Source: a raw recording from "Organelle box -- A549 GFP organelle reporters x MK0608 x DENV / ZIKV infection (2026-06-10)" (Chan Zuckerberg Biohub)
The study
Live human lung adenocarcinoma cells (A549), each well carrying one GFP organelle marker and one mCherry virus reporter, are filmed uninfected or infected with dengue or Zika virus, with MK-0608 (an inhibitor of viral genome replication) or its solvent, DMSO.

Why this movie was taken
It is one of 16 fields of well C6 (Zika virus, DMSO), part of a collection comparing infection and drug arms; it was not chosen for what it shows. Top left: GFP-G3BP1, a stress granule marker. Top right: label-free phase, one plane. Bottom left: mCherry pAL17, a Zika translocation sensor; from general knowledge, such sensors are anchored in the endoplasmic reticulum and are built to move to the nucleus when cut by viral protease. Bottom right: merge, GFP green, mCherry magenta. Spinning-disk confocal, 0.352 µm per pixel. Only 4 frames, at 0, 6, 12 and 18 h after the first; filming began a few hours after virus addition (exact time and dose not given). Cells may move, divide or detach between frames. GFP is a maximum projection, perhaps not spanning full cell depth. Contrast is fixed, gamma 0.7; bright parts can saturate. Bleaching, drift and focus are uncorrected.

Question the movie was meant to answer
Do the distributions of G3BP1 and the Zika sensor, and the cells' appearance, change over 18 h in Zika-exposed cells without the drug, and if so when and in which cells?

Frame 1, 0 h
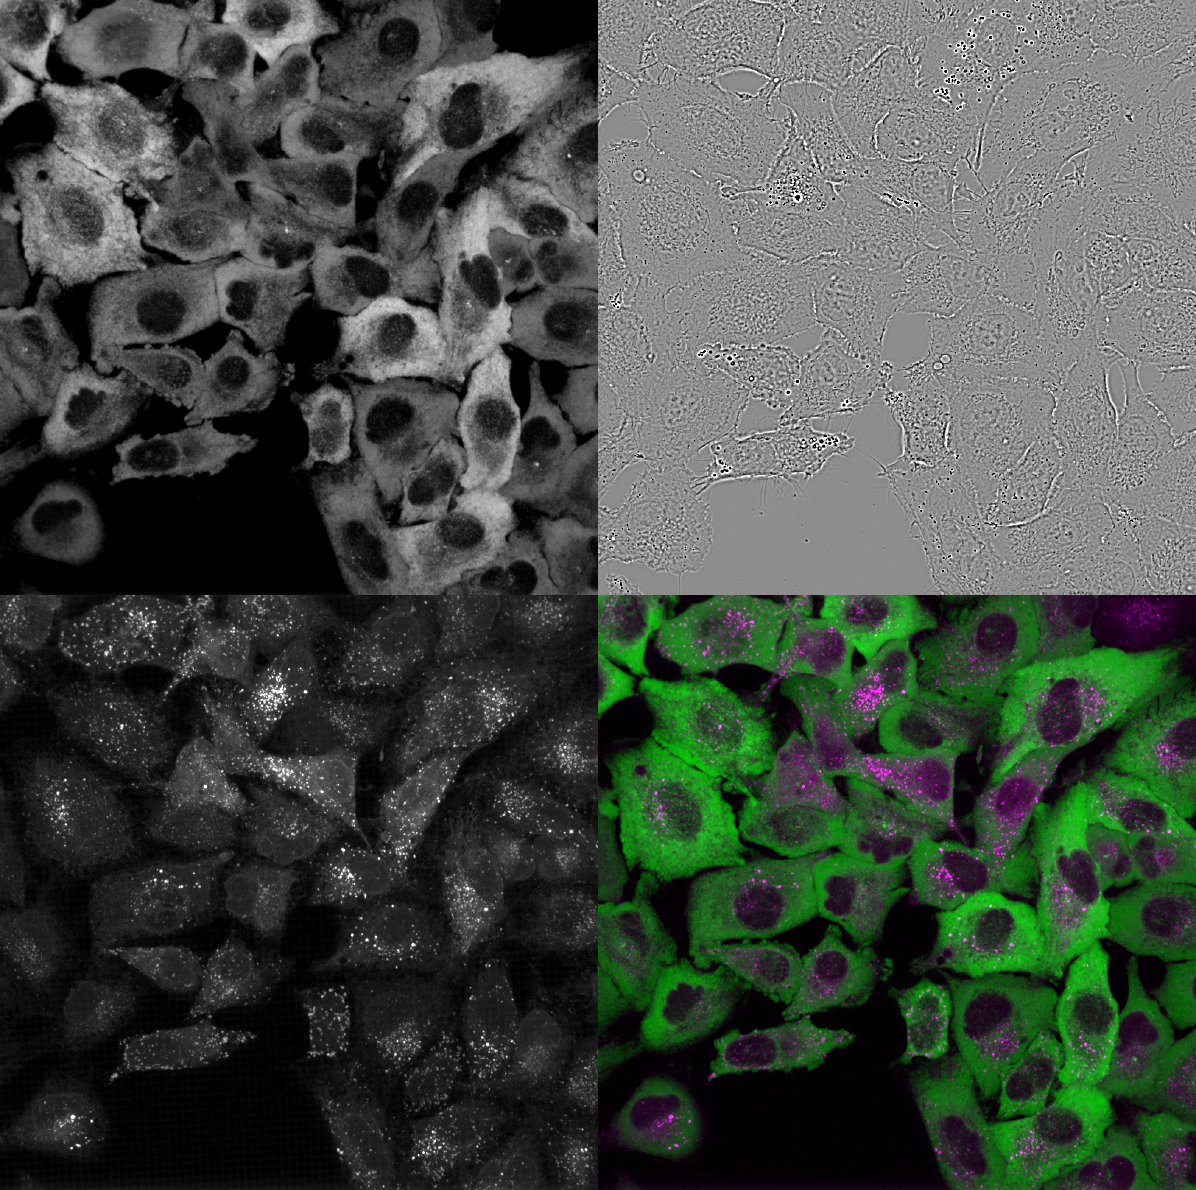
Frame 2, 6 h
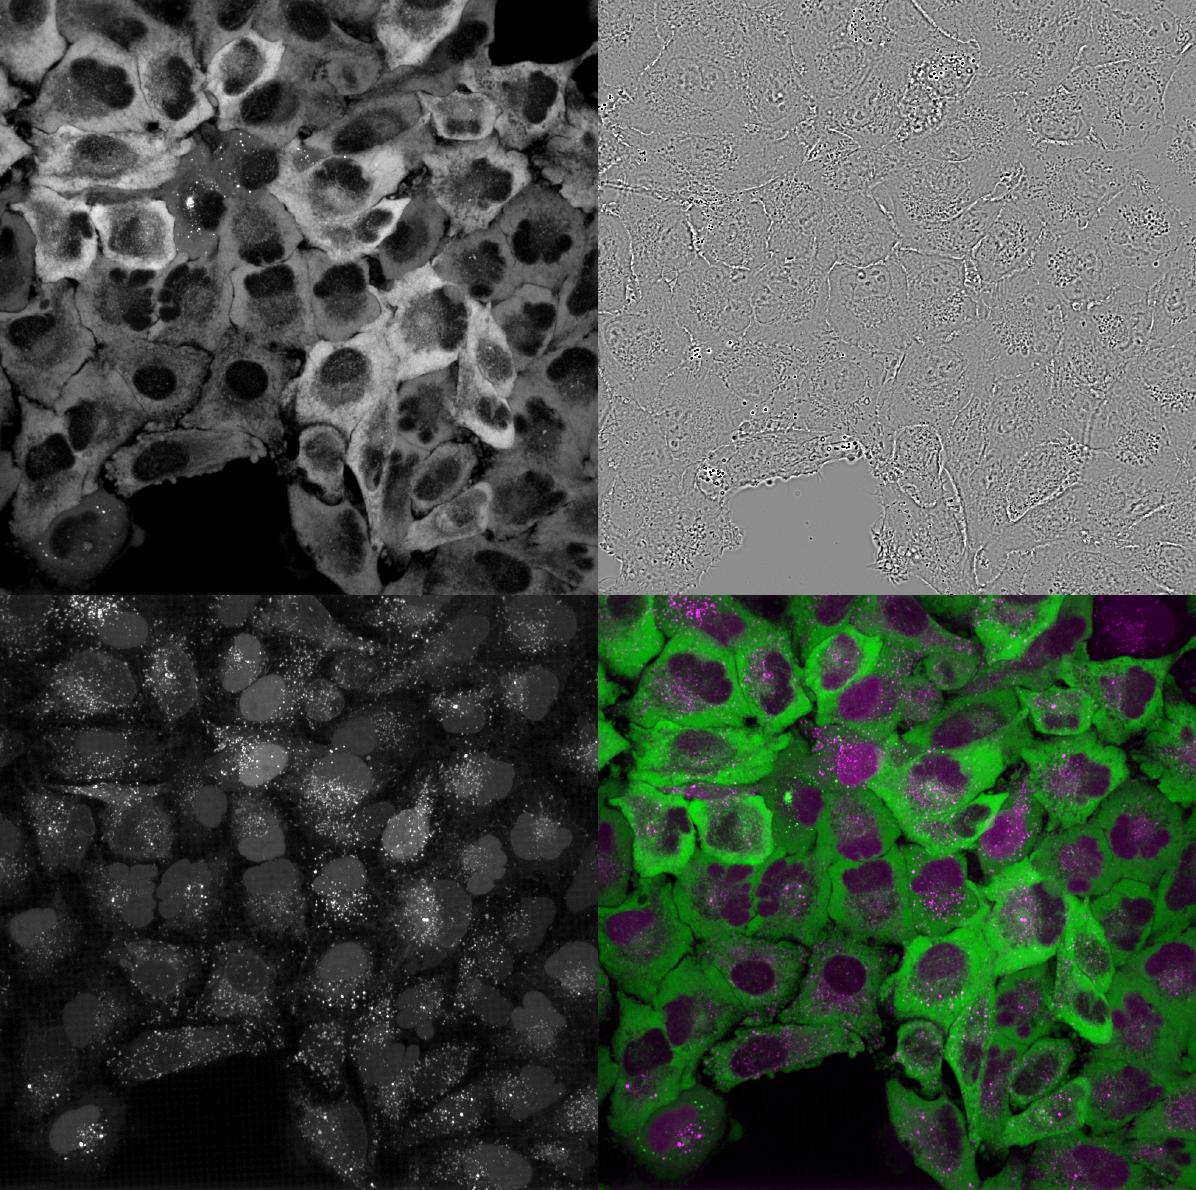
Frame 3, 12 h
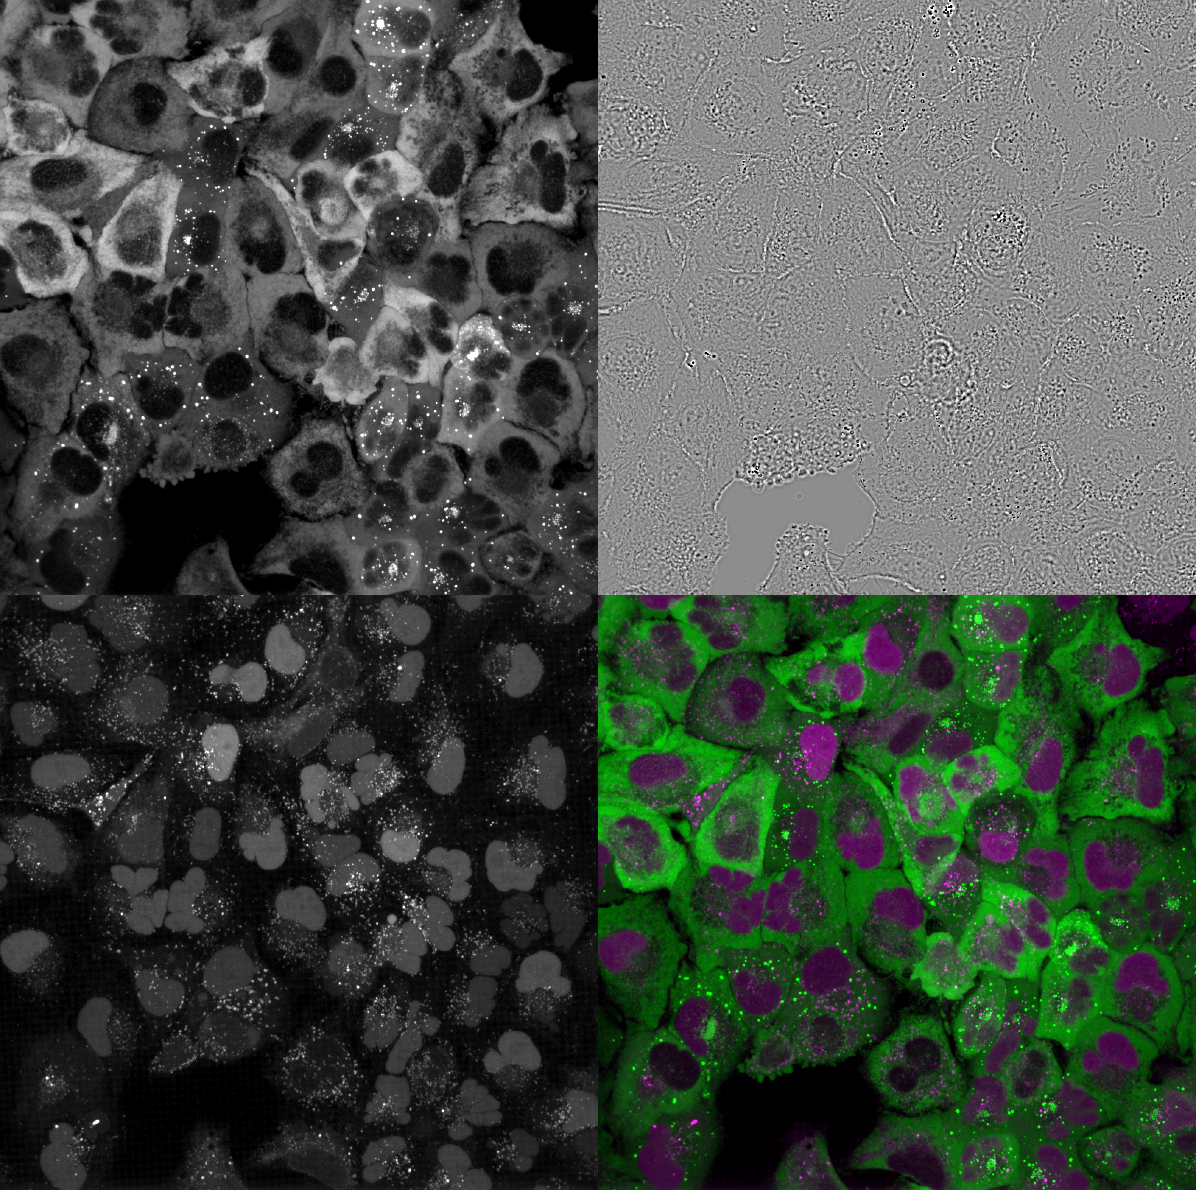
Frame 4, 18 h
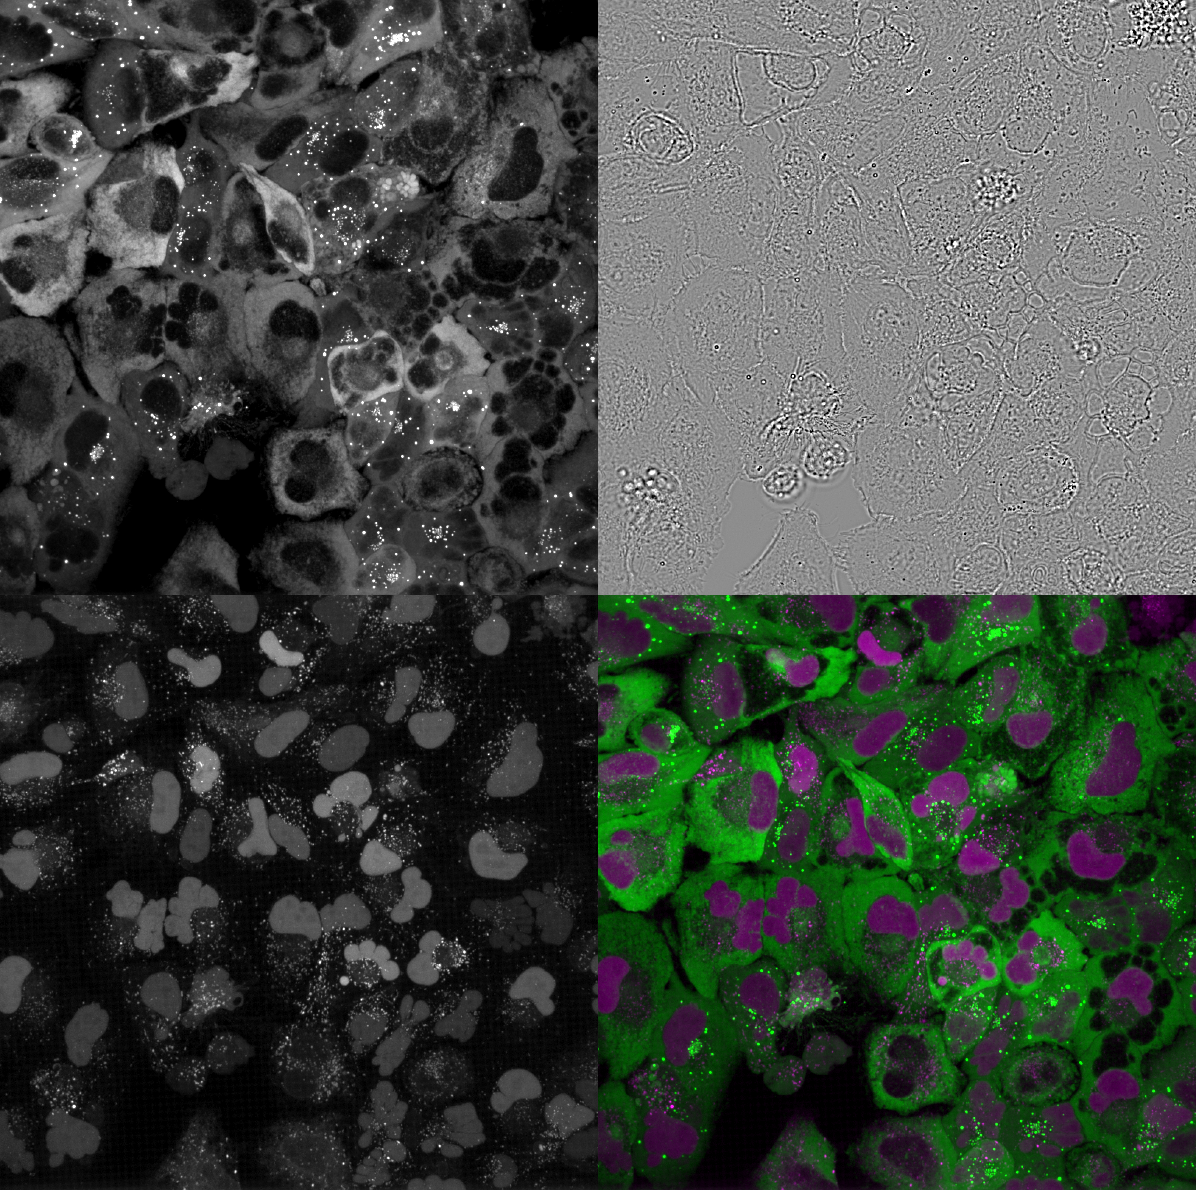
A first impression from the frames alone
Large vacuoles and abundant G3BP1 foci mostly occur in different infected cells. Frames: at 18 h the most vacuolated cells have sensor-positive nuclei but few foci, while nearby infected cells have many foci and no large vacuoles. Inference: infection may branch into an ER-swelling course driven by continued viral protein production and an RNA-sensing course marked by condensation. The alternative is one sequence, with foci dissolving just before vacuolation, which 6 h sampling cannot exclude.

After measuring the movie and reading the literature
Zika-infected cells: vacuoles or G3BP1 foci, rarely both
In one well of Zika-infected cells, 15 of 17 cells with large clear vacuoles had few G3BP1 granules, while many neighbouring infected cells were full of granules without visible large vacuoles; why cells differ was not tested.

In this Zika-infected well, large clear vacuoles and abundant G3BP1 foci mostly occur in different cells: 15 of 17 vacuolated cells over four fields were foci-poor at 18 h. What could not be run comes first: blind scoring of all sixteen fields, independent wells, finer time sampling, and any marker or gene-loss test of mechanism. An automated vacuole measure failed its control, so vacuoles were marked by hand.

The vacuoles are genuine: dark in G3BP1 and in the sensor, walled in phase. Many other dark "holes", especially in foci-rich cells, are lobes of sensor-filled nuclei.

Traced back by eye, the nine main-field vacuolated cells had 0-3 detected foci at 12 h; one ancestor is ambiguous and one already had small vacuoles. In the other direction, 0 of 17 foci cells marked at 12 h showed large vacuoles at 18 h. This argues against foci routinely dissolving before vacuolation, at 6 h resolution.

The separation is not strict. One main-field cell gained 14 foci beside small vacuoles. In C_6_15 one cell had both, one vacuolated cell had lost bright specks, and another cell lost its foci. Two of 17 foci-rich compares with about 8.7 expected, P about 0.0006 if cells were independent; with unblinded scoring this is support, not proof. In one uninfected movie neither state was seen; in one MK-0608 movie foci were few and late and no large vacuoles were seen.

The proposed driver, continued viral protein production, is not shown. Hand-marked vacuolated cells had brighter sensor nuclei at 12 and 18 h, but their nuclei shrank as they brightened and integrated signal fell slightly, to 0.91. Automated measures gave no consistent relation, and the significant ones ran the other way.

Maximum projection could hide vacuoles under thick cytoplasm in foci cells, whose nuclei often look overlaid, so only visible large vacuoles are claimed absent there. It cannot remove foci from vacuolated cells within the imaged depth, but depth outside the stack is unseen. Four frames can miss brief foci.

The nearest opened paper reviews Zika's ER-derived vacuolation and its suppression of stress granules separately; granules in a minority of infected cells are also known, and RNase L-dependent bodies of similar look exist in A549. Only the relation between the two in tracked cells appears new. Two alternative states is my best reading (about 60%); one course seen at different stages or doses remains open.

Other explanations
1. Foci dissolve, then vacuoles form (about 15% as the general rule). Against: 0 of 9 main-field vacuolated cells foci-rich at 12 h; 0 of 17 foci cells vacuolated by 18 h. For: in C_6_15, one vacuolated cell had bright specks at 12 h that were gone at 18 h, and another cell lost its foci (9 to 1) without clear large vacuoles. Foci lasting under 6 h are invisible.
2. Vacuoles first, foci later (about 10%). For: the main-field mixed cell gained 14 foci after having 0 at 12 h. Against: no other clear case.
3. Different infection timing or dose, so the classes are stages of one course (about 30%, overlaps with 1 and 2). Not excluded; vacuolated cells already had brighter sensor nuclei at 12 h, and foci cells might vacuolate after 18 h.
4. Projection hides vacuoles in foci cells. Partly open: many foci cells have pale, overlaid nuclei, so thicker cytoplasm could mask vacuoles; phase is one plane. It would not explain the lack of foci in vacuolated cells.
5. Lobed nuclei or gaps misread as vacuoles. Excluded for the scored main-field cells by mCherry and phase.
6. GFP-G3BP1 level sets foci. Weak: automated correlations are small and of mixed sign.

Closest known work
Nearest opened: PMC6971992 (review, passages read). It reports ER-derived vacuoles and paraptosis-like death in Zika infection (citing Monel 2017, not itself opened) and, separately, Zika suppression of stress granules. What is left as new: the cell-by-cell relation of the two in tracked cells.
PMC13288479 (passages read): p-eIF2alpha in 30-40% of WNV- or ZIKV-infected A549 cells; G3BP1 granules in about 30% of WNV-infected cells. Same cell line and heterogeneity; no vacuole passage matched my word search.
PMC6613768 (passages read): about 10% of Zika-infected Huh7 cells have stress granules. Fixed; no vacuole passage matched.
PMC8177694 (passages read): RNase L active in most but not all dengue-infected A549 cells; mRNA readout.
PMC7008361 (passages read): small punctate G3BP1 RNase L-dependent bodies in A549; poly(I:C), not Zika.
PMC11236161 (abstract only): Zika NS2B promotes eIF2alpha dephosphorylation and inhibits stress granules.

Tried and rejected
Automated vacuole area: rejected, it marks gaps and sensor-negative nuclei and gives similar or larger area in the uninfected movie, so no unbiased per-cell test exists here. Low-threshold foci detector: rejected, about 240-340 hits per frame in the uninfected movie; replaced by a strict one with 15-29 there. Automated nuclear sensor against foci: inconsistent, sometimes positive, so it goes against the brighter-nucleus reading. Fisher test in a check used a guessed third class and is not relied on. Saturation is below 0.6% of GFP pixels.

